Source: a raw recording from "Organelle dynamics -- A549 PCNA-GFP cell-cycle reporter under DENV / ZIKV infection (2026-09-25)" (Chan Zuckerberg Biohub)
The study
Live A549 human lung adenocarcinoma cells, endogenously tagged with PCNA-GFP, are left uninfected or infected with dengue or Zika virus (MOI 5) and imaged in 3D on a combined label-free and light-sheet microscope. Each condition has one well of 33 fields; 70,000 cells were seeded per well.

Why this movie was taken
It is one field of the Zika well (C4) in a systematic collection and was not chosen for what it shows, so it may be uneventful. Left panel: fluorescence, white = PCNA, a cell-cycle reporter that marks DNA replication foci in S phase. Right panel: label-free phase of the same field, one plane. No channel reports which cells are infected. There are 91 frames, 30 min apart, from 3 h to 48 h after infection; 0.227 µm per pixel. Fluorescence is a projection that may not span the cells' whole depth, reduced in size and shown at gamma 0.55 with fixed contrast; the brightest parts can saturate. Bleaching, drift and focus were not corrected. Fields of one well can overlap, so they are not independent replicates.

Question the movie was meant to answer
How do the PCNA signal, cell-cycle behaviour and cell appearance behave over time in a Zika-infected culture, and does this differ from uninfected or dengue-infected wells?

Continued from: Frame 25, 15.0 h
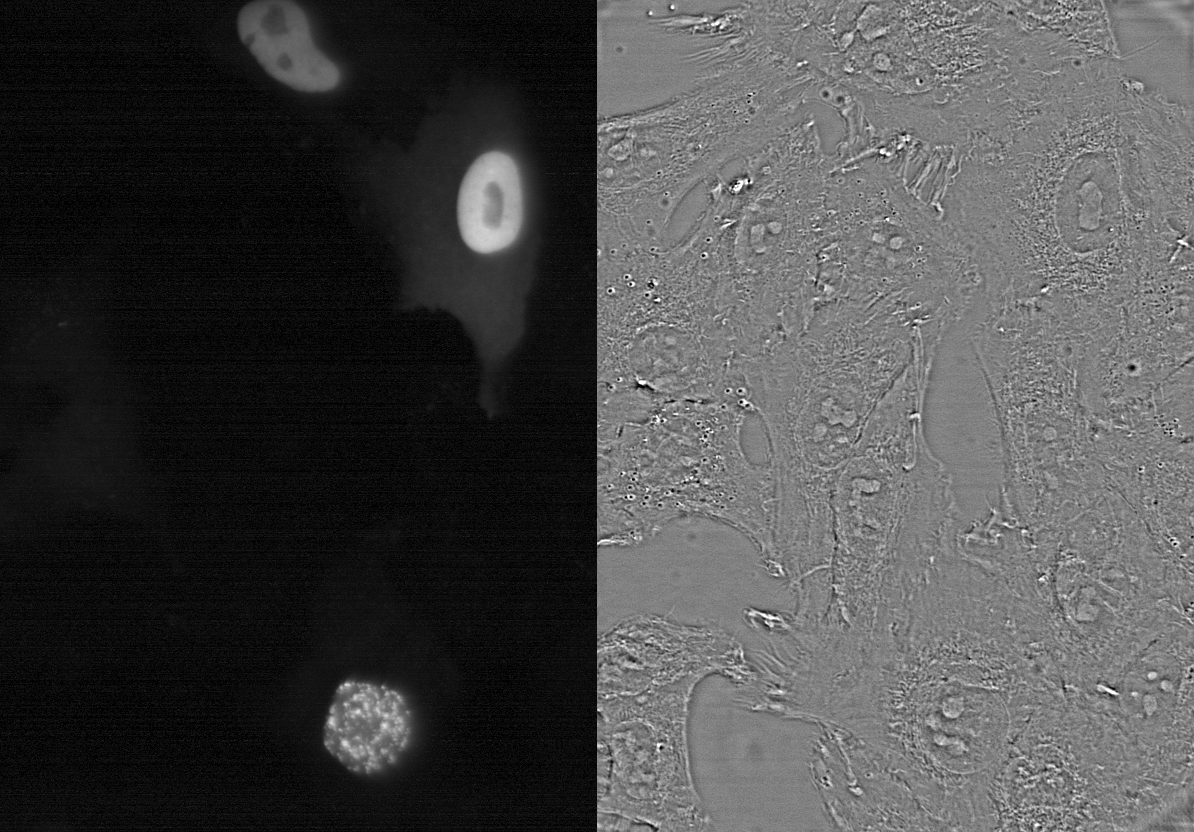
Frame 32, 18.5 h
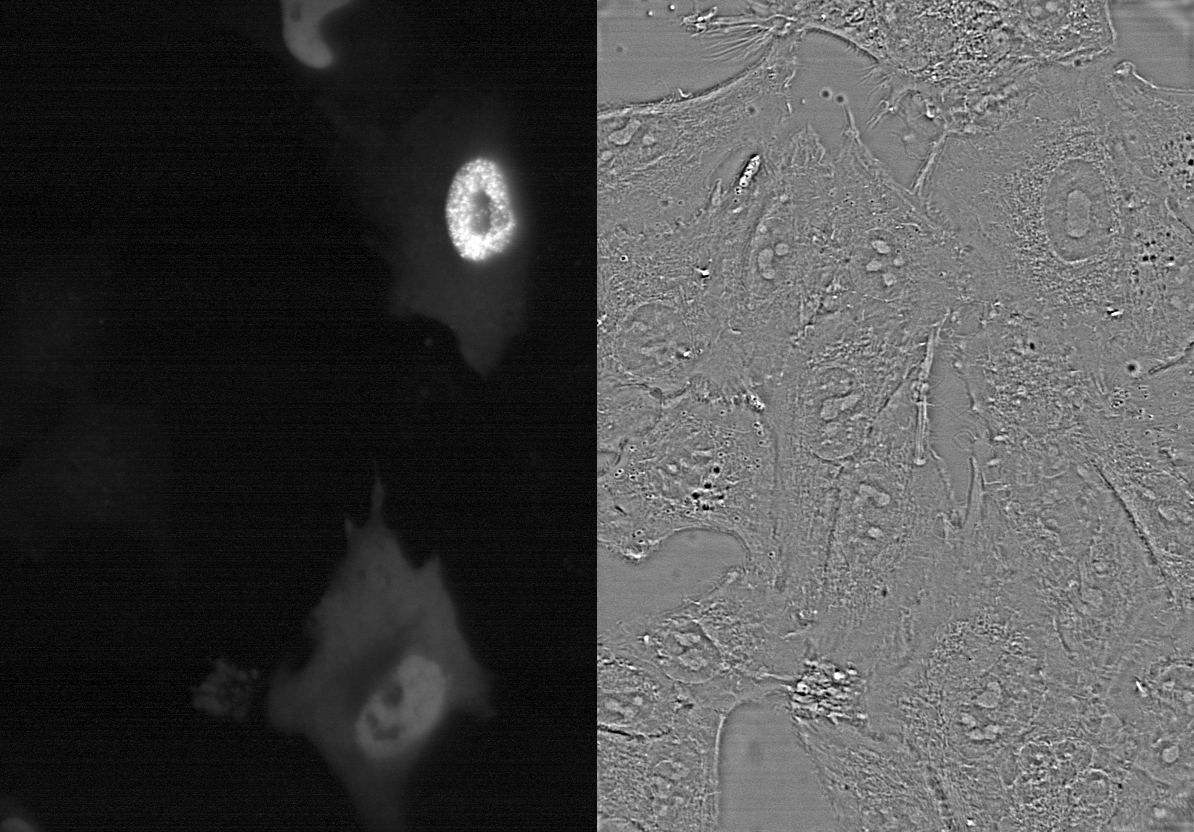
The elongated cell has finally entered S phase. Its PCNA was smooth until 17.0 h, broke into bright foci by 17.5 h and is now densely punctate, including around the nucleolus, as clamps probably load at newly fired origins. After at least 14 h without foci, a long G1 is the simplest reading, so the earlier G2 and arrest suggestions look wrong. Repair foci are a weaker alternative.

The lower cell completed S phase: its foci became fewer and larger by 16.0 h and were gone by 16.5 h. Between 18.0 and 18.5 h, much of its nuclear PCNA spread into the cytoplasm, outlining the cell and probably a ruffled edge at its left. Loss of the nuclear barrier fits best. The cell is still spread with distinct nucleoli, about 2 h after S, so an interphase envelope rupture is plausible, but early mitotic breakdown remains possible. A link to Zika is untested.

A spread left-hand cell has gathered small vacuoles beside its nucleus by 18.0 h; their origin is unknown. The upper cell stays smooth, consistent with G2, though its nucleus is now partly outside the field.

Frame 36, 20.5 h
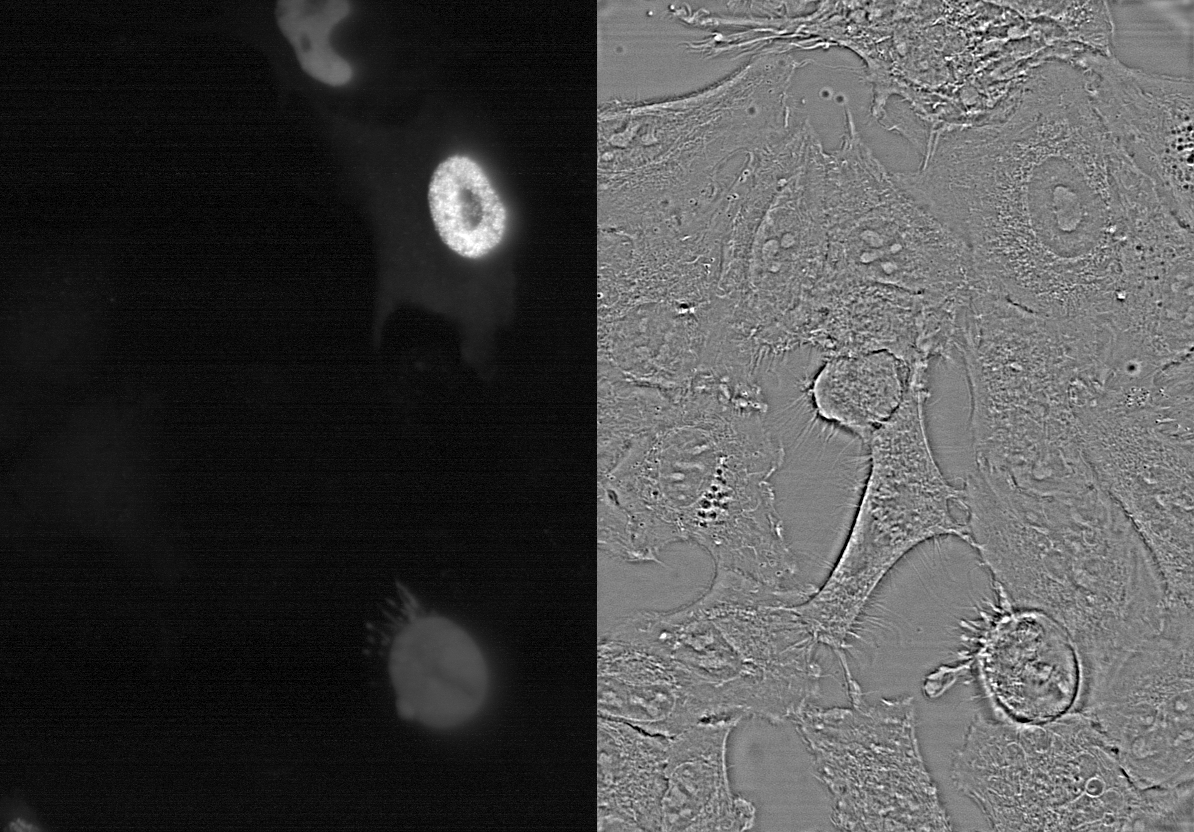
The lower labelled cell is in mitosis. Within 30 min of its PCNA spreading into the cytoplasm, the cell rounded, leaving labelled retraction fibres on one side. PCNA now fills it almost evenly, as expected once the nuclear envelope is gone. By 20.0 to 20.5 h a dark oblique band crosses its middle, probably aligned chromosomes excluding unbound PCNA. The leakage at 18.5 h was therefore most likely early mitotic breakdown, not interphase rupture. The cell has stayed round for at least 1.5 h without anaphase, longer than the division near 6 h, so a checkpoint delay is possible, but Zika's role is untested. Its small edge bleb is not evidence of death.

A central unlabelled-looking cell contracted from 19.5 h and is round with retraction fibres by 20.5 h, probably entering mitosis. The cell below it has narrowed as gaps open beside it.

The elongated cell remains densely punctate, supporting continued S phase over a transient repair response. The upper nucleus, partly back in view, stays smooth, about 6 h after its foci disappeared.

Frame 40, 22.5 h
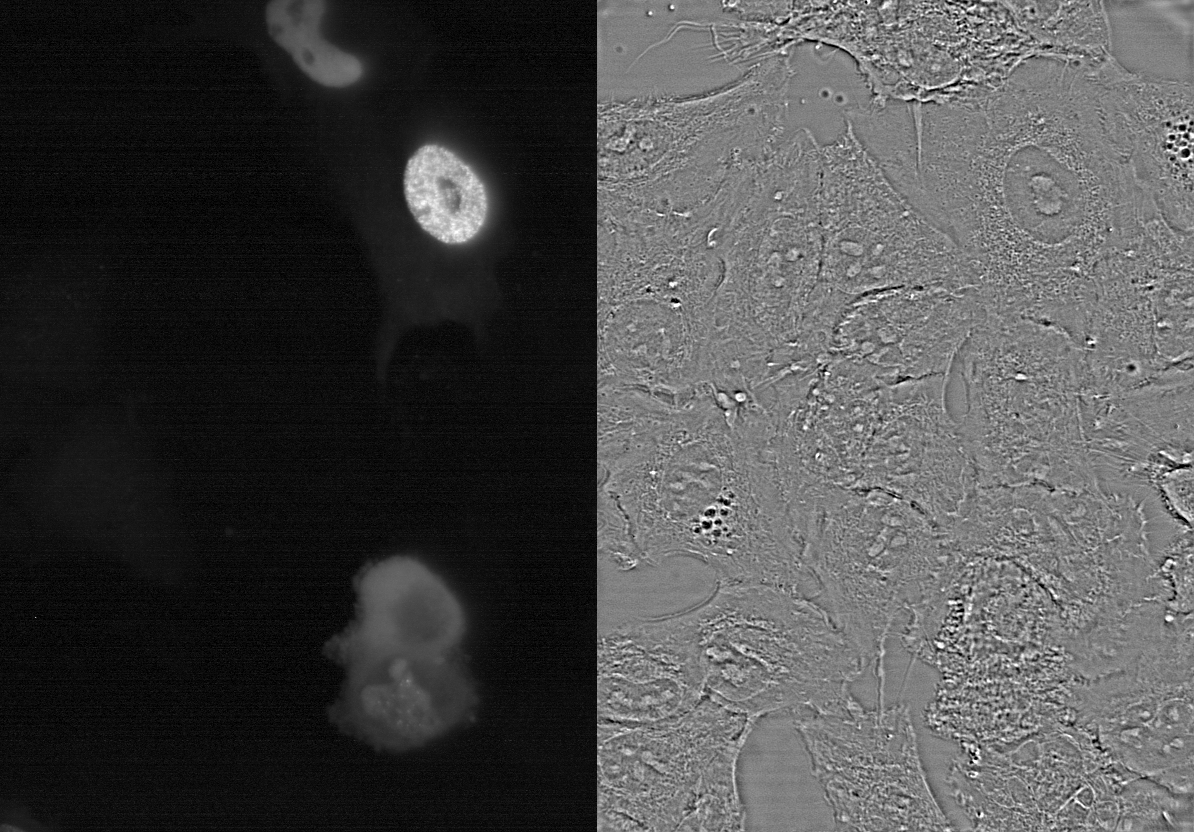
The lower labelled cell has divided, so its metaphase was at most delayed, not permanently arrested. Anaphase probably began soon after 20.5 h: by 21.0 h the cell was elongated and indented, and by 21.5 h a deep cleft separated two daughters. Their blebs probably release cortical pressure during actomyosin contraction, and the daughters then spread, which argues against immediate death.

Nuclear recovery looks unequal. The lower daughter has regained PCNA in an irregular, lobed, granular nucleus, probably by import through a rebuilt envelope, whereas the upper keeps a darker central area, perhaps chromatin or a nucleus that has not yet concentrated PCNA. Unequal focus or a segregation error could contribute.

The round central cell probably divided too. By 21.0 h two granular, flattening bodies lay where it had been, and by 22.5 h two nucleated cells occupy its ground, although no plate or furrow was captured. The cell below it drew into a spindle at 21.0 h, then respread.

In the spread left-hand cell the vacuoles beside the nucleus have enlarged, without other damage. The elongated cell stays densely punctate, about 5 h into S phase, and the upper nucleus remains smooth, consistent with prolonged G2.

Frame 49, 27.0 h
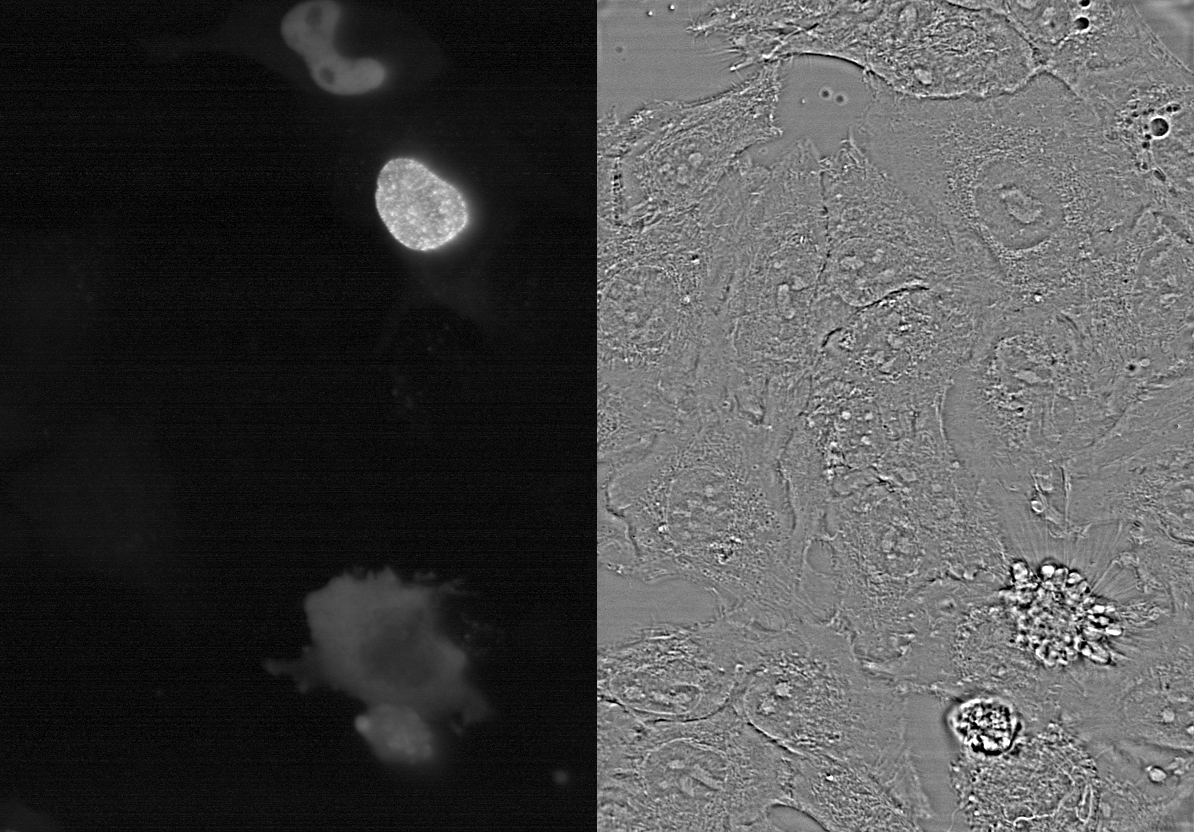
The lower daughter of the delayed mitosis has probably died. It spread until about 25.0 h, withdrew by 25.5 h, blebbed intensely at 26.0 h and is now a small, refractile body still holding PCNA. Apoptosis is likely, with actomyosin contraction driving the blebs, though no death marker confirms it. Its early respreading was therefore no sign of lasting viability. Its sister remains attached but has retracted, and still keeps PCNA out of its nuclear area, so envelope repair or import may have failed. Mitotic damage or infection could underlie both defects.

An apparently unlabelled neighbour has also begun violent blebbing on retraction fibres, a second probable death. Zika cytotoxicity is plausible at this hour, but most neighbours stay spread. An upper-left cell contracted at 25.0 h, was round on retraction fibres at 25.5 h and had respread by 26.0 h, probably a rapid mitosis cut off by the margin. The left-hand cell's vacuoles have shrunk almost away, so that change was reversible.

The elongated cell remains in S phase about 9.5 h after onset: its foci coarsened around 25.0 h, and now include clear rim signal, fitting mid-S. The upper nucleus is still smooth about 13 h after its foci vanished, so G2 delay or arrest is increasingly likely.

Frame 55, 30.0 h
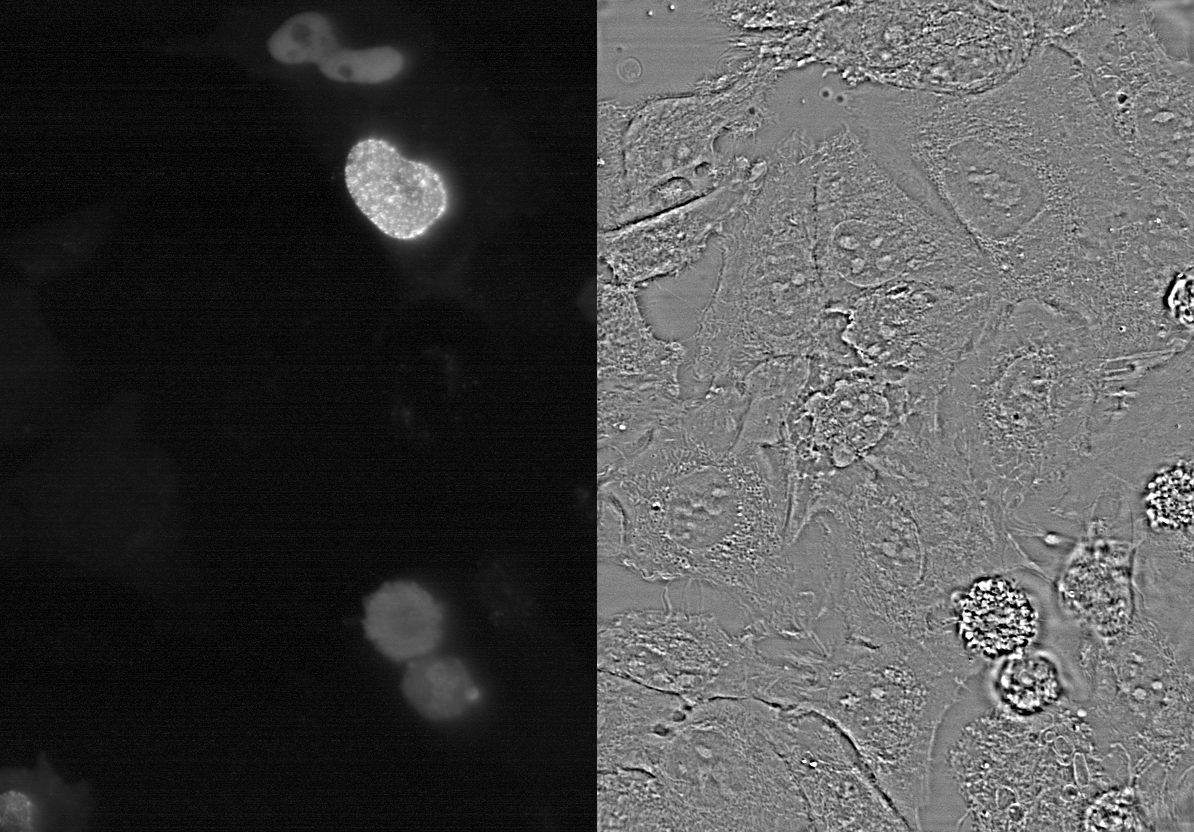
The surviving daughter of the delayed mitosis has now probably died too. It stayed attached until 29.0 h, with PCNA still excluded from its nuclear area, then blebbed over its whole surface by 29.5 h and became compact and refractile by 30.0 h. Similar deaths in both sisters suggest a shared cause, such as inherited mitotic damage or infection, though apoptosis has no direct marker here.

The neighbour that blebbed at 27.0 h lost most of its blebs and became a smoother, lower-contrast body, perhaps through swelling and membrane failure. Other granular, rounded cells have appeared at the margins, so probable death is spreading, as expected if Zika is cytotoxic. A central cell changes differently: since 28.0 h its thick cytoplasm has heaped into vesicle-like lobes around the nucleus, leaving a thin, still attached skirt. Internal membrane swelling or organelle clustering could do this.

Division persists: a faintly labelled left-margin cell rounded on retraction fibres at 29.5 h and was replaced by two spread bodies by 30.0 h, probably daughters.

The elongated cell's PCNA foci are larger and more discrete, with rim signal, fitting mid-to-late S after 12.5 h. The upper nucleus remains smooth but is now deeply constricted, or is two overlapping nuclei.

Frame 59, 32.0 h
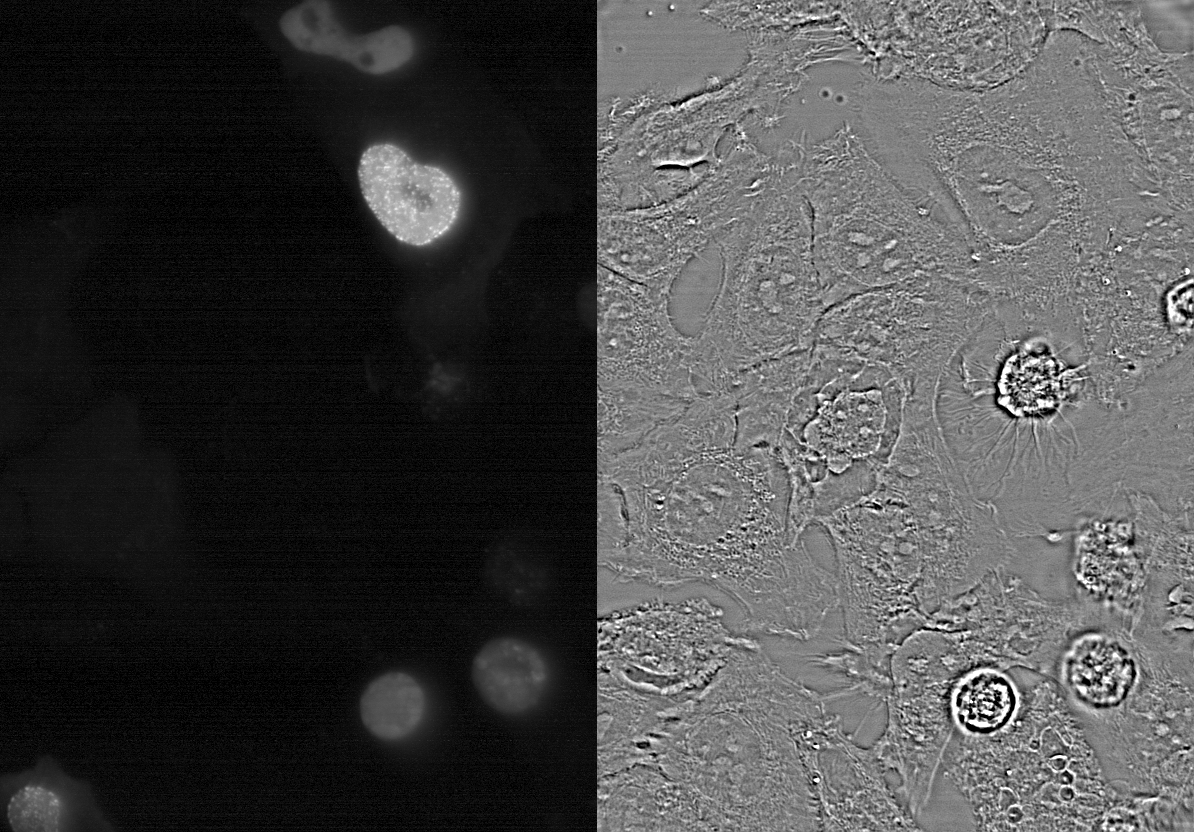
Another apparently unlabelled cell, right of the field's centre, has probably begun to die. It was spread at 31.0 h, but by 31.5 h it had contracted into a densely blebbed body on radiating retraction fibres, and it remains compact. Rounding for mitosis is the alternative, but the blebbing resembles the earlier deaths and no chromosome plate is visible.

The upper dying sister stopped blebbing by 30.5 h and became a smooth, smaller sphere. Both sisters shifted and separated, so their adhesion is largely lost, yet they keep PCNA, suggesting their membranes have not fully ruptured. A cell beside them holds clearer large vacuoles; Zika causes ER-derived vacuolation in other cells, but their origin is unknown here.

The formerly elongated cell's foci are sparser and more peripheral, fitting late S after 14.5 h. The lower-left labelled nucleus is punctate, probably also in S phase. The upper nucleus's lobes now look joined by a bridge, favouring one constricted nucleus over two overlapping ones.

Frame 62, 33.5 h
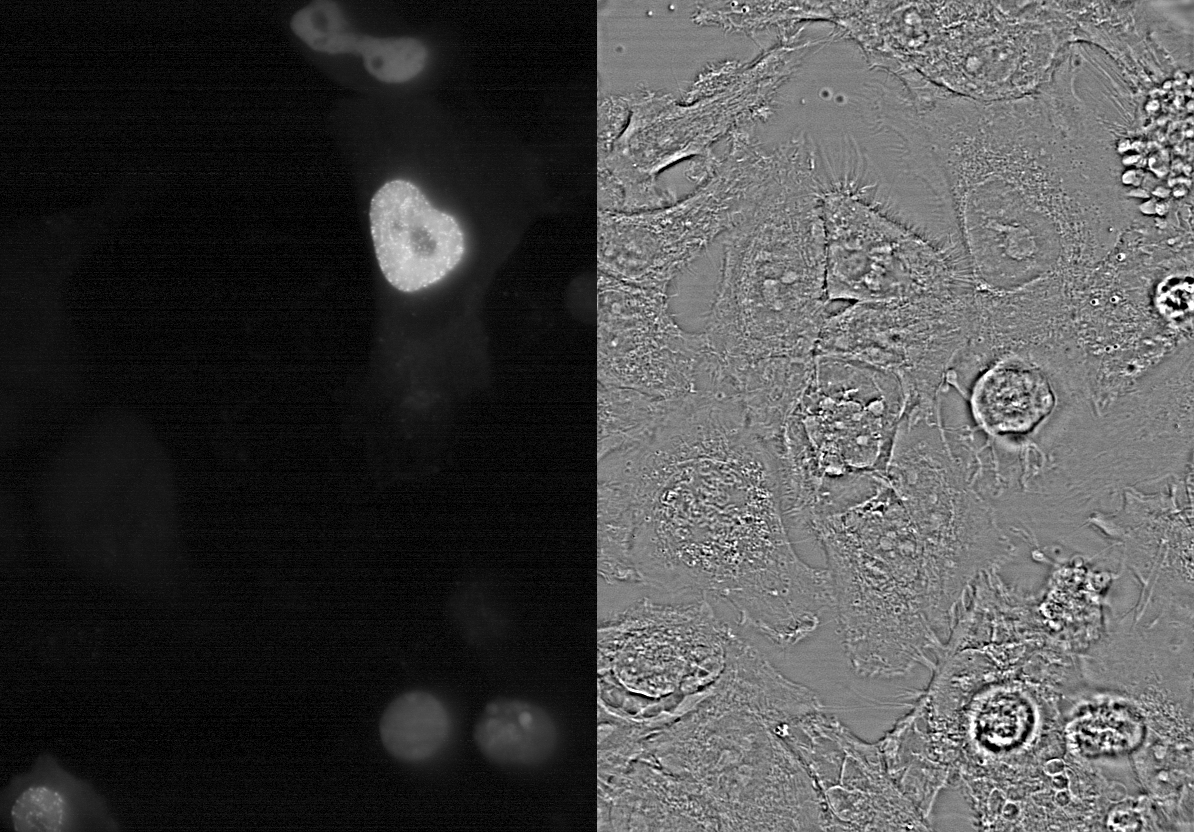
Probable death is spreading through the culture. A cell at the upper right margin, spread at 33.0 h, has become a cluster of large blebs by 33.5 h, fitting abrupt actomyosin contraction that tears the cortex from the membrane. The body right of centre lost its dense blebs by 32.5 h, then became larger, smoother and less refractile as its retraction fibres dwindled. This repeats the earlier deaths and suggests swelling after apoptosis; with no chromosome plate or furrow, mitosis looks less likely. The dead sisters still hold PCNA, one now with a brighter clump inside.

Above the centre, a polygonal cell is probably entering mitosis. Its nucleoli, distinct at 32.5 h, have gone, and by 33.5 h it has pulled in onto retraction fibres with a ragged, dense bar across its middle, probably condensed chromosomes gathering toward a plate.

The formerly elongated cell still replicates 16 h after S-phase onset, but its foci have faded to roughly half their 31.5 h contrast, while its nucleus moves backward by under half its length. The upper nucleus's bridge has thinned, supporting deepening constriction. Zika cytotoxicity is plausible but needs the uninfected wells for comparison.

